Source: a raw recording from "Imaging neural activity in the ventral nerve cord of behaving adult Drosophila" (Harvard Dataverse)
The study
The authors open the dorsal thorax of adult flies for two-photon imaging of nerve cord neurons while the legs can move on a spherical treadmill.

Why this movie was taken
It is one whole trial of many, collected to assess the functional properties of DNa01, a pair of descending neurons (brain to nerve cord) labelled by split-GAL4 line SS00731. There is no control group. Left: x-z cross-section of the neck connective cutting the axons; vertical is depth, stretched by the optics. Cyan is GCaMP6s (calcium), red is tdTomato (activity-independent), white is both. Cyan rising relative to red reports calcium; shared shifts or changes suggest tissue motion, which is not corrected. Spots are not individually identified and may include other axons; the fly's left/right is unrecorded. 0.145 µm/px horizontally; depth scale unknown. Right: infrared side view of the tethered female on the ball, scale unknown, synchronised within about 1 frame; black where video is missing (it covers 0.7-235.5 s). Yellow is a computed tint marking moving pixels. 325 frames, 0.727 s apart, 0-235.5 s; each neural frame averages 2 scans, smoothed, fixed contrast. One behaviour snapshot per frame, so steps and walking direction are not resolved. No air puff was detected.

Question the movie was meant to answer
Does calcium in these axons change over the trial, do the spots change together or separately, and how does this relate to the fly's movements?

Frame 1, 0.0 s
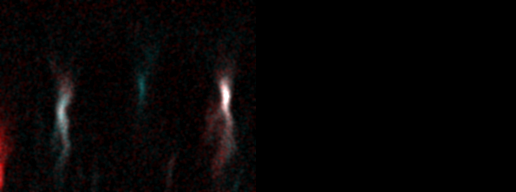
DNa01 is a pair of descending neurons that carries brain commands through the neck connective to leg circuits in the nerve cord. Spikes travelling down such axons probably open voltage-gated calcium channels. GCaMP6s then brightens and fades slowly, so it reports recent firing smoothed over about a second or more, while tdTomato shows how much axon lies in the imaging plane. In other work, DNa01 activity is linked to walking and steering, and a difference between the two sides goes with turning [PMC12279373]. This trial asks whether calcium rises during the fly's spontaneous movements, and whether the two sides rise together or separately.

At this first moment two outer profiles, about 24 µm apart, carry both proteins and are the likeliest DNa01 pair. One has slightly more GCaMP6s than tdTomato along much of its length; the other is brighter in both, with a tdTomato-richer deep part. Their different ratios could reflect expression or resting calcium as well as firing, so one frame cannot show which is more active. A faint GCaMP6s-dominated profile between them may be another axon, and the tdTomato-only structure at the edge offers no calcium readout. Behaviour video has not begun, so the fly's state is unknown.

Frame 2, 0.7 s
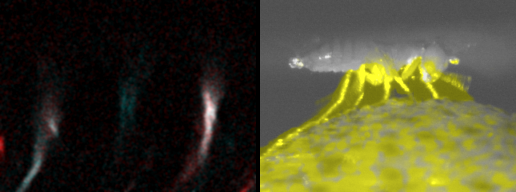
The fly is active at the first moment its behaviour is visible: its legs and the ball surface both register motion, so it is probably pushing the ball in a bout of walking, although one snapshot cannot show steps or direction.

In the neck, the connective itself has moved. Both outer axons and the faint one between them shift about 2.5 µm the same way, keep roughly their spacing, and carry GCaMP6s and tdTomato along together. Their deep ends now sweep toward the same side, probably because the tissue moved while the scan was passing through depth. Leg and body effort pulling on the neck is a likely cause.

Neither outer axon gains GCaMP6s clearly relative to tdTomato. The dimmer axon loses some of both proteins, as expected if it slid partly out of the plane, while the brighter one is smeared in depth without losing total signal. So movement does not yet come with a convincing calcium rise here, but with no video at 0 s, the fly may already have been moving then.

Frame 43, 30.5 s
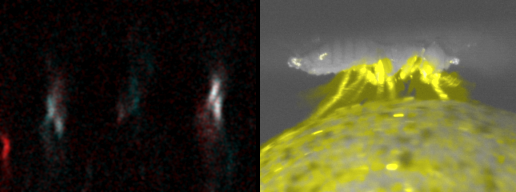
The two outer axons, the likely DNa01 pair, now appear to change calcium separately while the fly keeps moving. In the brighter axon, GCaMP6s climbs relative to tdTomato over about 10-20 s, is greatest near 20 s, remains high at 25 s and is back near balance by 30.5 s. The dimmer axon is tdTomato-dominated for much of that time, then regains GCaMP6s by 30.5 s.

Shared neck motion should not push the two ratios in opposite directions, so the brighter axon probably fired more first, with the balance then shifting toward its partner. Different axon segments or overlapping tdTomato-rich tissue entering the plane could still contribute. The forked profiles are probably two displaced scans averaged together, not extra axons.

Legs and ball register motion at every sampled moment, so movement alone does not explain the imbalance. Turning could, given other DNa01 work, but direction is unresolved here. The middle profile stays faint and GCaMP6s-dominated, without a clear rise.

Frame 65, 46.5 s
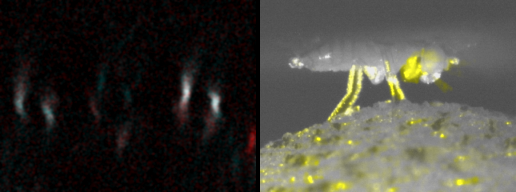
The fly stops walking near the end of this interval and probably begins grooming its head. It hesitates earlier too: the ball slows at 37-38 s, and at 40.0-40.7 s it only drifts while the forelegs are off it and moving in front of the head, probably a brief groom. Walking then resumes, until at 46.5 s the middle and hind legs stand on an almost still ball while movement concentrates around the head and forelegs.

The return of calcium to the dimmer axon at 30.5 s was brief. By 33-36 s the brighter axon is GCaMP6s-rich and its partner tdTomato-dominated, again suggesting unequal firing. The brighter axon dips around the brief groom, lowest at 41 s, and recovers within about a second of walking again, so its firing may fall when walking is interrupted. The dimmer axon stays low until about 42 s, then climbs steadily while the fly walks and becomes GCaMP6s-rich at 46.5 s. Most of that rise precedes the stop, so the stop cannot have caused it; a change in steering drive or a newly exposed axon segment could.

The neck is displaced sideways at 46.5 s: every axon appears twice, offset about 4 µm, supporting the two-scan explanation of forked profiles. Foreleg or head movement probably pulls the connective.

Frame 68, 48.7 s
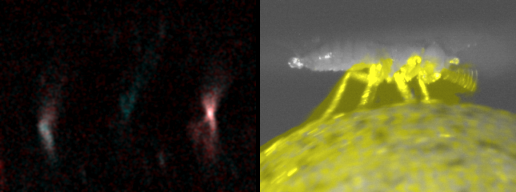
The fly's pause ends here. It grooms with its forelegs through 48.0 s, then moves all its legs and the ball together at 48.7 s, probably resuming walking. The foreleg-grooming reading from 46.5 s gains support: the middle and hind legs stay planted on an almost still ball while both forelegs reach out in front of the head, as in foreleg rubbing.

The brighter axon loses GCaMP6s relative to tdTomato in steps, from near balance at 46.5 s to tdTomato-dominated at 48.7 s. Its firing probably dropped during the pause, with calcium and the slow sensor decaying over about 2 s. No rise accompanies the first vigorous movement, although sensor lag could hide one.

Its partner dips toward tdTomato at 48.0 s, then is GCaMP6s-rich again in its deep part, so the two axons again differ. The brighter axon's deep end also fans out at 48.7 s as the connective shifts, so newly exposed tdTomato-rich tissue may exaggerate the contrast. The middle profile shows no clear rise.

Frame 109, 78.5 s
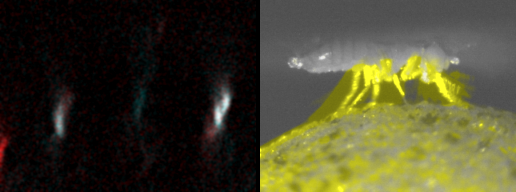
The brighter likely DNa01 axon regains calcium within about 2 s of the 48.7 s restart, and the pair then trades calcium between sides as the fly keeps moving. The brighter axon, tdTomato-dominated at the end of the pause, is back near its usual walking level by 50.9 s, consistent with renewed firing that the sensor's lag had hidden. It falls again by 53.8 s as its partner becomes GCaMP6s-rich, and by 57-59 s this has reversed.

The partner then climbs and is GCaMP6s-rich for most of 62-73 s, peaking at 71.2 s while the brighter axon dips. The neck jumps about 4-5 µm at that moment, but both displaced images of the partner are GCaMP6s-rich along their whole length, so scan offset does not explain the peak. By 77-78 s the brighter axon is GCaMP6s-rich and its partner tdTomato-leaning, and at 78.5 s the partner is near balance. Repeated opposite shifts strengthen the case for unequal firing, as descending drive to steer would produce, since shared neck motion should not swap the ratios.

A tdTomato-rich deep flank persists on the brighter axon even when its main part is GCaMP6s-rich. It is probably separate tissue or a different segment, so how much of it enters the plane can still bias the balance. Legs and ball register motion in every sample, so movement alone does not set the balance. The middle profile stays faint, without a clear rise.

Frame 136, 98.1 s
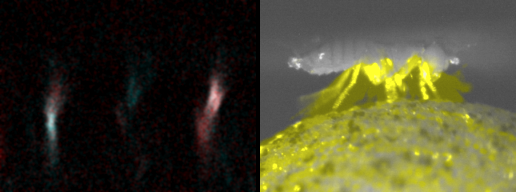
The fly makes a short halt in this interval, and the brighter likely DNa01 axon loses calcium around it. After a momentary near-stop at 90.1 s it walks on, then slows at 95.2 s and stands on an almost still ball at 96.0 s, with hind, middle and a foreleg planted. It starts moving again at 96.7 s and is fully under way by 97.4 s.

Before this, the pair exchanges calcium during walking. Both axons are near balance or GCaMP6s-rich around 80-81 s. From 88 to 91 s the brighter axon stays high while its partner becomes tdTomato-dominated; by 93-94 s the partner has regained GCaMP6s and the brighter axon has slipped somewhat, a swap that would suit descending steering drive passing to the other side.

The large drop comes at the halt. The brighter axon goes from tdTomato-leaning at 95.2 s to its lowest point so far at 97.4 s, and is partly recovered by 98.1 s. It dropped through the 46.5 s pause as well, so its firing probably falls when walking stops, with calcium and the slow sensor decaying for a second or two afterward. Its tdTomato stays near its usual level, so the axon did not simply leave the plane. The partner stays GCaMP6s-rich throughout, so the halt does not quiet both sides. The middle profile stays faint.

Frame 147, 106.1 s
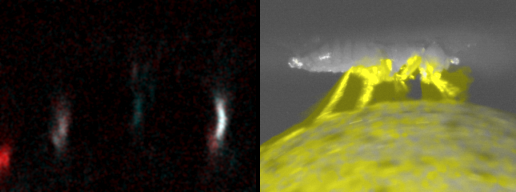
The brighter likely DNa01 axon completes its recovery as the fly walks again after the 96 s halt, and the pair swaps quickly. It goes from tdTomato-dominated at 98.1 s to near its usual walking level by 99.6-100.3 s, about 3 s after movement restarted, and stays high with a partial dip at 104.7 s. A recovery this fast that then persists suggests renewed, continued spiking, since calcium and the sensor would otherwise decay over a few seconds. A similar return followed the 48.7 s restart. Its tdTomato-rich deep flank persists, which supports separate tissue or a different segment there.

Its partner loses GCaMP6s by 99.6-100.3 s, regains some at 103-105 s while the brighter axon stays fairly high, then becomes tdTomato-leaning by 106.1 s. The sides can thus be high together. The partner also looks dimmer in both proteins when it falls, so a changed axon segment may exaggerate its losses.

Legs and ball register motion in every sample. Ball blur alternates strong and weak while the brighter axon stays mostly high, so its calcium does not simply track momentary ball speed; turning remains possible but unresolved. The middle profile stays faint.

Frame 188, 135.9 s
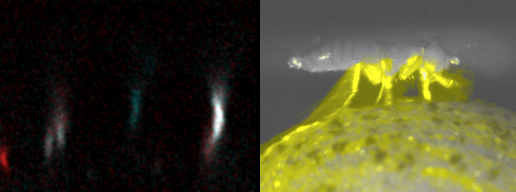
The likely DNa01 pair trades calcium once more during continued movement, with the brighter axon usually dominating. It is GCaMP6s-rich at 115-116 s while its partner is tdTomato-dominated. Within about 1.5 s the partner gains GCaMP6s, peaking at 119.2 s as the brighter axon slips toward tdTomato, and it stays raised until about 124 s. By 125-126 s the original imbalance is back, and it is strong again at 130.8 s. A few seconds of firing on the partner's side, with a drop on the other, fits this and would suit a brief change in steering drive. A weaker exchange follows near 134 s.

All three profiles lean the same way at 116.3, 120.7 and 130.8 s, yet the ratios differ, so the visible tilt of the connective does not explain the exchange. At its peak around 119-120 s the partner's gain runs along most of its length, which makes it harder to blame on a new segment; later it is clearest in the deep part.

By 135.9 s both outer axons are closer to balance, with the partner dim and doubled by neck motion. Ball texture is sharper then, probably reflecting slower rotation, but legs and ball register motion throughout. The middle profile shows no clear rise.

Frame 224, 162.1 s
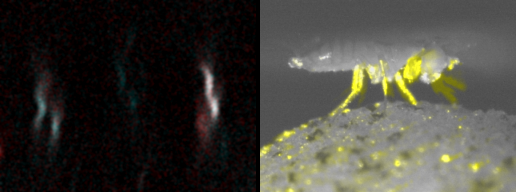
The fly stops walking abruptly and probably grooms its head. Legs and ball register strong motion through 161.4 s; at 162.1 s the middle and hind legs stand on an almost still ball while the forelegs move in front of the head.

During walking, the dimmer axon is tdTomato-leaning from 141 to 147 s, becomes briefly GCaMP6s-rich around 148-149 s as the brighter axon dips a little, and then hovers near balance, falling toward tdTomato around 157-158 s when the brighter axon is GCaMP6s-rich. By 162.1 s the partner is mildly GCaMP6s-rich and the brighter axon has slipped to slightly tdTomato-leaning. The partner was also GCaMP6s-rich at the 46.5 s pause, so its activity may be tied to stopping or foreleg movement, but it was already recovering during the last few seconds of walking, as it was before that pause. Drive for a turn just beforehand is another possibility.

Both displaced images of the partner show the gain, so scan offset alone does not explain it. However, the connective is pulled sideways in both pauses, and grooming posture could expose the same GCaMP6s-rich segment each time. The middle profile shows no rise.

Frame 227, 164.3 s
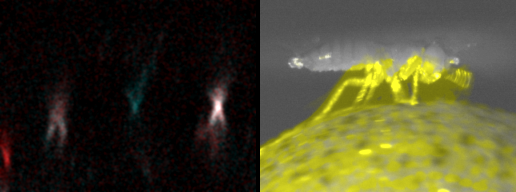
The fly ends its pause and probably resumes walking, with the brighter likely DNa01 axon at a low point as it does. It is still planted and grooming at 162.8 s, with a foreleg extended before the head; by 163.5 s legs and ball move together.

The brighter axon, slightly tdTomato-leaning at 162.1 s, falls sharply by 162.8 s, before walking restarts, and is no higher at 163.5 s. It also lost GCaMP6s during the first pause and around the 96 s halt, so its firing probably drops when the fly stops. By 164.3 s it has turned upward but still leans toward tdTomato, as expected if firing resumes with walking and the sensor lags. Its partner moves the other way: GCaMP6s-rich in its deep part at 162.8 s, it declines to tdTomato-leaning by 164.3 s, consistent with calcium and sensor decay after a burst near the stop.

The connective returns about 3-4 µm sideways and its tilt changes, so different segments may contribute. The middle profile looks somewhat stronger in GCaMP6s at 162.8-164.3 s, but without usable tdTomato this could equally be axon entering the plane.

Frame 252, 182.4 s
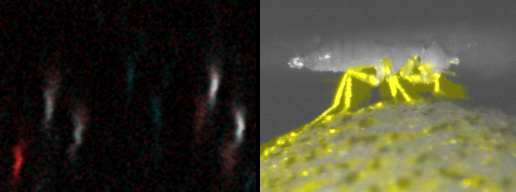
The brighter axon regains calcium after the fly resumes walking, in two stages. It rebounds partly within about 3 s of the restart, to 166.5 s, sags to tdTomato-leaning at 167-170 s, then climbs gradually and is GCaMP6s-rich by 178-182 s. A single burst would rise and then decay, so this build-up fits firing that resumes with walking and is later increased or repeated.

Its partner moves differently. It is low at 165-166.5 s, gains GCaMP6s in its deep part by 170 s during the brighter axon's sag, fades at 172-173 s as that axon recovers, and partly returns at 174 s and 179 s. Its upper part stays tdTomato-leaning, so these changes again depend on the segment seen and are weaker evidence for separate firing.

Legs and ball register motion throughout, but the ball is much sharper at 182.4 s, so the fly is probably slowing or about to stop. The connective is then pulled sideways, with the doubled profiles about 4 µm apart as at 46.5 s, yet the partner is only near balance. That weakens the idea that this posture always exposes a GCaMP6s-rich segment. The middle profile shows no clear rise.

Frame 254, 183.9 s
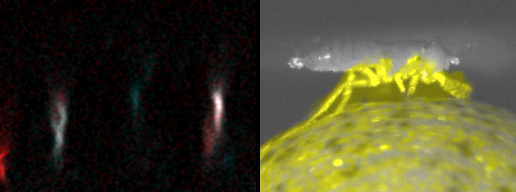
The fly does not settle into a pause. After a brief slowing it is moving vigorously again, with legs and ball strongly blurred at 183.2 and 183.9 s, so my expectation at 182.4 s that it might be about to stop was not borne out.

As it speeds up, the likely DNa01 pair shifts in opposite directions again. The brighter axon goes from slightly GCaMP6s-rich to tdTomato-leaning by 183.2 s and stays so, while its partner's deep part becomes GCaMP6s-rich. Firing may be passing to the partner, as in a change of steering drive, or the brighter axon may be showing the delayed effect of the slowing, as it did after the earlier stops. A similar imbalance accompanied the restart at 48.7 s. At the 163.5 s restart, however, the partner was losing GCaMP6s, so this is not a fixed signature of walking onset.

The neck's large sideways offset ends at the same time, and the brighter axon gains tdTomato, so part of its rapid ratio drop probably reflects a different segment rather than calcium decay alone. The middle profile looks slightly stronger, probably because its two displaced images now overlap.

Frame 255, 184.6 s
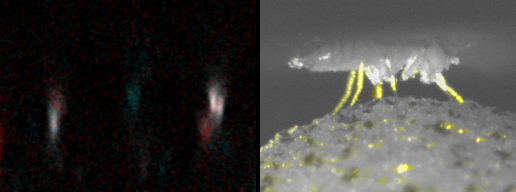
The fly brakes abruptly, going from vigorous movement to near standstill within one sample. Its hind legs, middle legs and one foreleg now reach the ball, with only slight movement in the legs and a small displacement of the ball texture. As in the halt at 96 s, and unlike the grooming pauses, there is no sign of foreleg grooming, so this is probably a brief halt or slow step. The burst at 183.2-183.9 s was therefore short, and the slowing at 182.4 s may have begun a stop-start phase.

Calcium does not follow this sudden drop in movement. The partner's deep part remains GCaMP6s-rich beneath a tdTomato-leaning upper part, and the brighter axon moves at most slightly toward balance, with its tdTomato-rich deep flank intact. GCaMP6s decays too slowly for 0.7 s to show whether firing stopped. The brighter axon and the middle profile have also broadened, probably because the neck moved between the two averaged scans, so the small ratio changes are not convincing.

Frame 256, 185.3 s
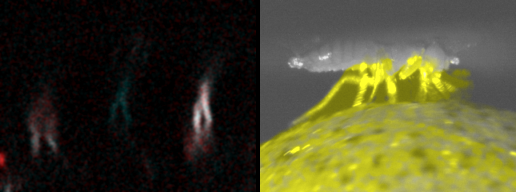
The halt was only momentary: the fly is moving vigorously again 0.7 s later, with all its legs and the ball strongly blurred and a hind leg stretched far back. This supports a stop-start phase rather than a grooming pause, although a single snapshot cannot separate walking from a brief kick or struggle.

The neck connective moves with this effort. All three profiles slide about 1.5-2 µm the same way and fork at their deep ends, as expected when two scans taken at different neck positions are averaged.

The partner's GCaMP6s-rich deep part disappears, leaving both displaced images dim and balanced to tdTomato-leaning. Its firing may have dropped, but GCaMP6s probably decays too slowly to lose this much in 0.7 s, so a different segment in the plane is likely to contribute. The brighter axon stays near balance or slightly tdTomato-leaning, and its tdTomato-rich flank spreads. Neither axon shows a convincing calcium rise at this restart, though sensor lag could hide one.

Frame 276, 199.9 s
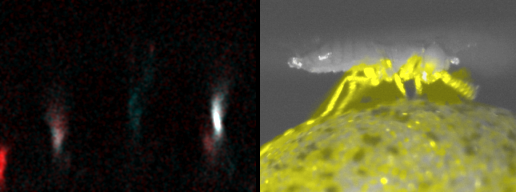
The brighter likely DNa01 axon regains calcium within about 2 s of the 185.3 s restart, probably by renewed firing that the sensor's lag had hidden. It goes from slightly tdTomato-leaning to GCaMP6s-rich by 187.5 s and stays modestly so, most clearly at 197 s. It also recovered within about 2-3 s of the 48.7 and 96.7 s restarts, and partly so after 163.5 s, so a delayed return of firing may be a common, if variable, part of resuming walking.

Its partner is tdTomato-dominated at 187.5-188.3 s, gains GCaMP6s to become rich in its deep part at 192.6 s, and leans back toward tdTomato by 197.7-199.9 s. A short burst and decay would fit. Both displaced images show the gain at 194.8 s, but its restriction to the deep part still allows a segment change. The brighter axon stays high meanwhile, so the sides overlap rather than exchange.

Legs and ball register motion in every sample, though sharper ball texture at 190.4 and 199.9 s suggests momentary slowing. Neither slowing comes with a clear calcium drop in the brighter axon, although near-saturation of its core could hide small changes. The middle profile stays faint.

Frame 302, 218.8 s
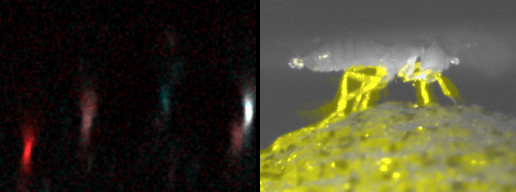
The likely DNa01 pair seems to trade calcium twice during continued movement. At 202.8 s the partner's deep part becomes GCaMP6s-rich as the brighter axon slips to near balance. The brighter axon is GCaMP6s-rich again by 206-209 s while its partner fades toward tdTomato. A weaker version recurs at 211.6-213 s, and it follows a moment at 210.8 s when the fly slows almost to a stop, so the brighter axon's dip there may reflect interrupted walking rather than steering. By 215.9-218.8 s the brighter axon is GCaMP6s-rich and its partner tdTomato-dominated. Short bouts of firing alternating between sides would fit brief steering corrections. The brighter axon is compact with a spread flank at 202.8, 212.2 and 218.8 s, yet stays GCaMP6s-rich at the last, so that geometry alone does not set its ratio.

By 218.8 s the ball looks sharper and the forelegs reach down toward it while the hind legs gather under the abdomen, so the fly is probably slowing. The connective shifts about 4 µm, bringing the tdTomato-only structure fully into view. The partner's low GCaMP6s then further weakens the idea that slowing or sideways displacement reliably makes it GCaMP6s-rich. The middle profile varies slightly, without a sustained rise.

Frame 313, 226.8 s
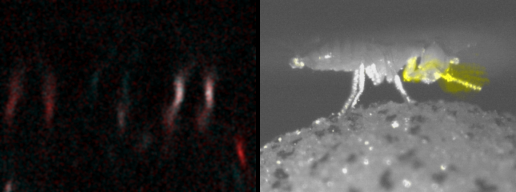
The fly interrupts walking twice, and each time GCaMP6s falls relative to tdTomato in the brighter likely DNa01 axon. From 219.6 to 221.7 s its forelegs stay mostly planted on a slow ball while the hind legs work beneath and behind the abdomen, stretched back clear of the ball at 220.3 s. This is probably hind-leg or abdomen grooming, though a kick is possible. Legs and ball move strongly again at 222.4-223.9 s. By 225.3 s the ball has nearly stopped and a foreleg reaches ahead of the head, and at 226.1-226.8 s only head and forelegs move, probably grooming.

The brighter axon falls to tdTomato-dominated by 221.7 s, recovers to near balance by 223.9 s as the fly walks, then declines again to lean toward tdTomato by 226.8 s. Falling firing followed by calcium and sensor decay fits, as at the earlier pauses. Both displaced images at 226.8 s, about 4 µm apart, agree, although dimming in both proteins allows a segment change.

Its partner stays tdTomato-dominated throughout, even during the walking at 222-224 s and while grooming, so the gains at 46.5 and 162.1 s are not a reliable pause signal. The middle profile's deep end now carries tdTomato, probably another segment or neighbouring axon exposed by neck movement.

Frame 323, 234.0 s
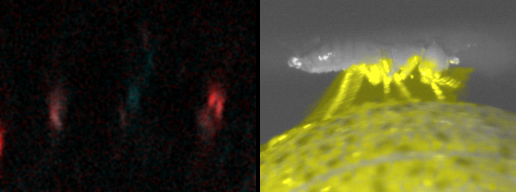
The fly stops grooming and stands still, and both likely DNa01 axons fall to their lowest GCaMP6s levels relative to tdTomato so far. From 227.6 to 232.6 s the visible legs, including a foreleg, stay planted with no detected motion. The brighter axon goes from tdTomato-leaning to strongly tdTomato-dominated by about 230.4 s, its ratio halving roughly every 3 s, then holds. This is the trial's cleanest evidence that its firing drops at rest: the neck is nearly still and tdTomato stays steady while GCaMP6s alone falls, so axon slipping out of the plane is unlikely. A fall over several seconds fits calcium and sensor decay.

Its partner, already low before the stop, sinks a little further, so both sides are quiet together. In other work, DNa01 is hyperpolarised when a walking fly briefly stops [PMC12279373]. The middle profile keeps its GCaMP6s, so detection was not generally lost. The brighter axon's deep flank changes little, supporting separate tissue there.

The legs stir at 233.3 s, and by 234.0 s legs and ball move vigorously, probably walking. The brighter axon shows little calcium rise yet. Its partner is already less tdTomato-dominated, its ratio up by about half or more within 0.7 s, which could be early firing or a changed segment as the profile shortens.

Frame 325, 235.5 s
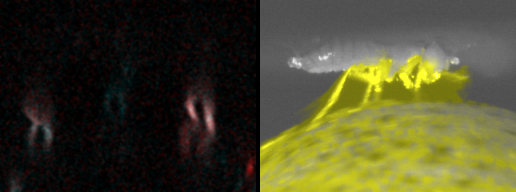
Both likely DNa01 axons regain calcium within about 2 s of the fly leaving its standstill, probably because descending firing resumes on both sides as walking restarts. The brighter axon goes from strongly tdTomato-dominated at 234.0 s to moderately tdTomato-leaning by 235.5 s, while its partner, which began rising first, reaches near balance with a balanced to mildly GCaMP6s-rich deep part. At 234.8 s one displaced image of the brighter axon is still tdTomato-dominated and the other paler; by 235.5 s both are paler. A rapid rise between scans would fit, but so would different segments.

The connective shifts about 5 µm sideways, then partly back, and splits the brighter axon into two weaker images. Summed over both, its tdTomato is almost unchanged from the standstill while its GCaMP6s more than doubles, so the recovery is not just axon leaving the plane, although a different segment could still contribute. The middle profile doubles but does not gain GCaMP6s, arguing against a general signal increase.

Legs and ball register motion throughout, with sharper ball texture at 234.8 s suggesting a momentary slowing. This joint rise suggests that the pair can share drive as well as exchange it, but the trial ends before its persistence can be tested.

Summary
DNa01 axons carry brain commands to leg circuits in the nerve cord. GCaMP6s probably reports their recent firing, smoothed over seconds, while tdTomato helps separate calcium from movement of the axon. The two outer profiles, about 24 µm apart, are the likely pair. While the fly moved, probably walking, their GCaMP6s:tdTomato ratios often shifted in opposite directions, with exchanges near 20-30, 52-59, 71-77, 88-94, 116-126 and 202-209 s, though they could also be high together. Walking was interrupted by probable foreleg grooming (40.0-40.7, 46.5-48.0, 162.1-162.8, 225.3-226.8 s), brief halts (96.0, 184.6 s), probable hind-leg grooming (219.6-221.7 s) and a standstill (227.6-232.6 s). The brighter axon lost relative GCaMP6s around most of these, clearly at the 46.5, 96 and 162 s stops and the 220 s interruption, and reached its lowest ratio at standstill, when its partner was at its lowest too. After most restarts it recovered within about 2-3 s, though only partly after 163.5 s, and both axons were rising at 235.5 s. The neck connective shifted repeatedly, and different axon segments probably exaggerated some changes.

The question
The movie answers this partly. Calcium very probably changes in the brighter axon; the fall at standstill is the best evidence, because the neck was nearly still and tdTomato stayed bright. After six stops or slowings between 37 and 185 s its ratio dropped by about a fifth on average within 0.7-2.2 s, more than at other times, so its calcium goes with walking and falls when walking is interrupted. It can also dip during movement (53.8, 71.2 s). The partner showed no consistent change at those short stops and fell with the brighter axon only in the final standstill. While the fly moved, fast changes in the two axons were moderately opposed (correlation about -0.5), which shared neck motion does not readily explain; the middle profile shows no sustained rise. In other work, DNa01 predicts steering and hyperpolarises at brief stops [PMC12279373], which fits both patterns, but turning is unresolved here. In another trial of this fly both outer axons also fell at rest, but showed no opposed changes while moving, so the exchange may not be general. Uncorrected motion leaves cause open.

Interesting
1. The brighter axon dropped at short stops while its partner often stayed high (96 s, for example), yet both were low at the long standstill. One side might keep firing during a brief stop, or the partner's steering signal may outlast walking. Confidence is moderate for the pattern, low for its cause. Compare short and long stops across flies with ball rotation tracked, using motion-corrected ratios.

2. The partner's deep part often became GCaMP6s-rich while its upper part stayed tdTomato-leaning (192.6 s, for example), though at 71.2 s it was GCaMP6s-rich along its whole length. This could mean local calcium differences along the axon, two neighbouring axons, or uneven reporter expression. Confidence is moderate for the pattern, low for its cause. Volumetric imaging with a calcium-insensitive GFP control, plus single-cell labelling, would separate these.

3. The connective moved sideways by about 4-5 µm around some pauses and movement changes (46.5, 182.4, 226.8 s). Head or foreleg effort may strain the neck, and could also activate neck proprioceptors. Confidence is high for displacement, low for its source. Track head, legs and connective together at high speed, with the head fixed or free.

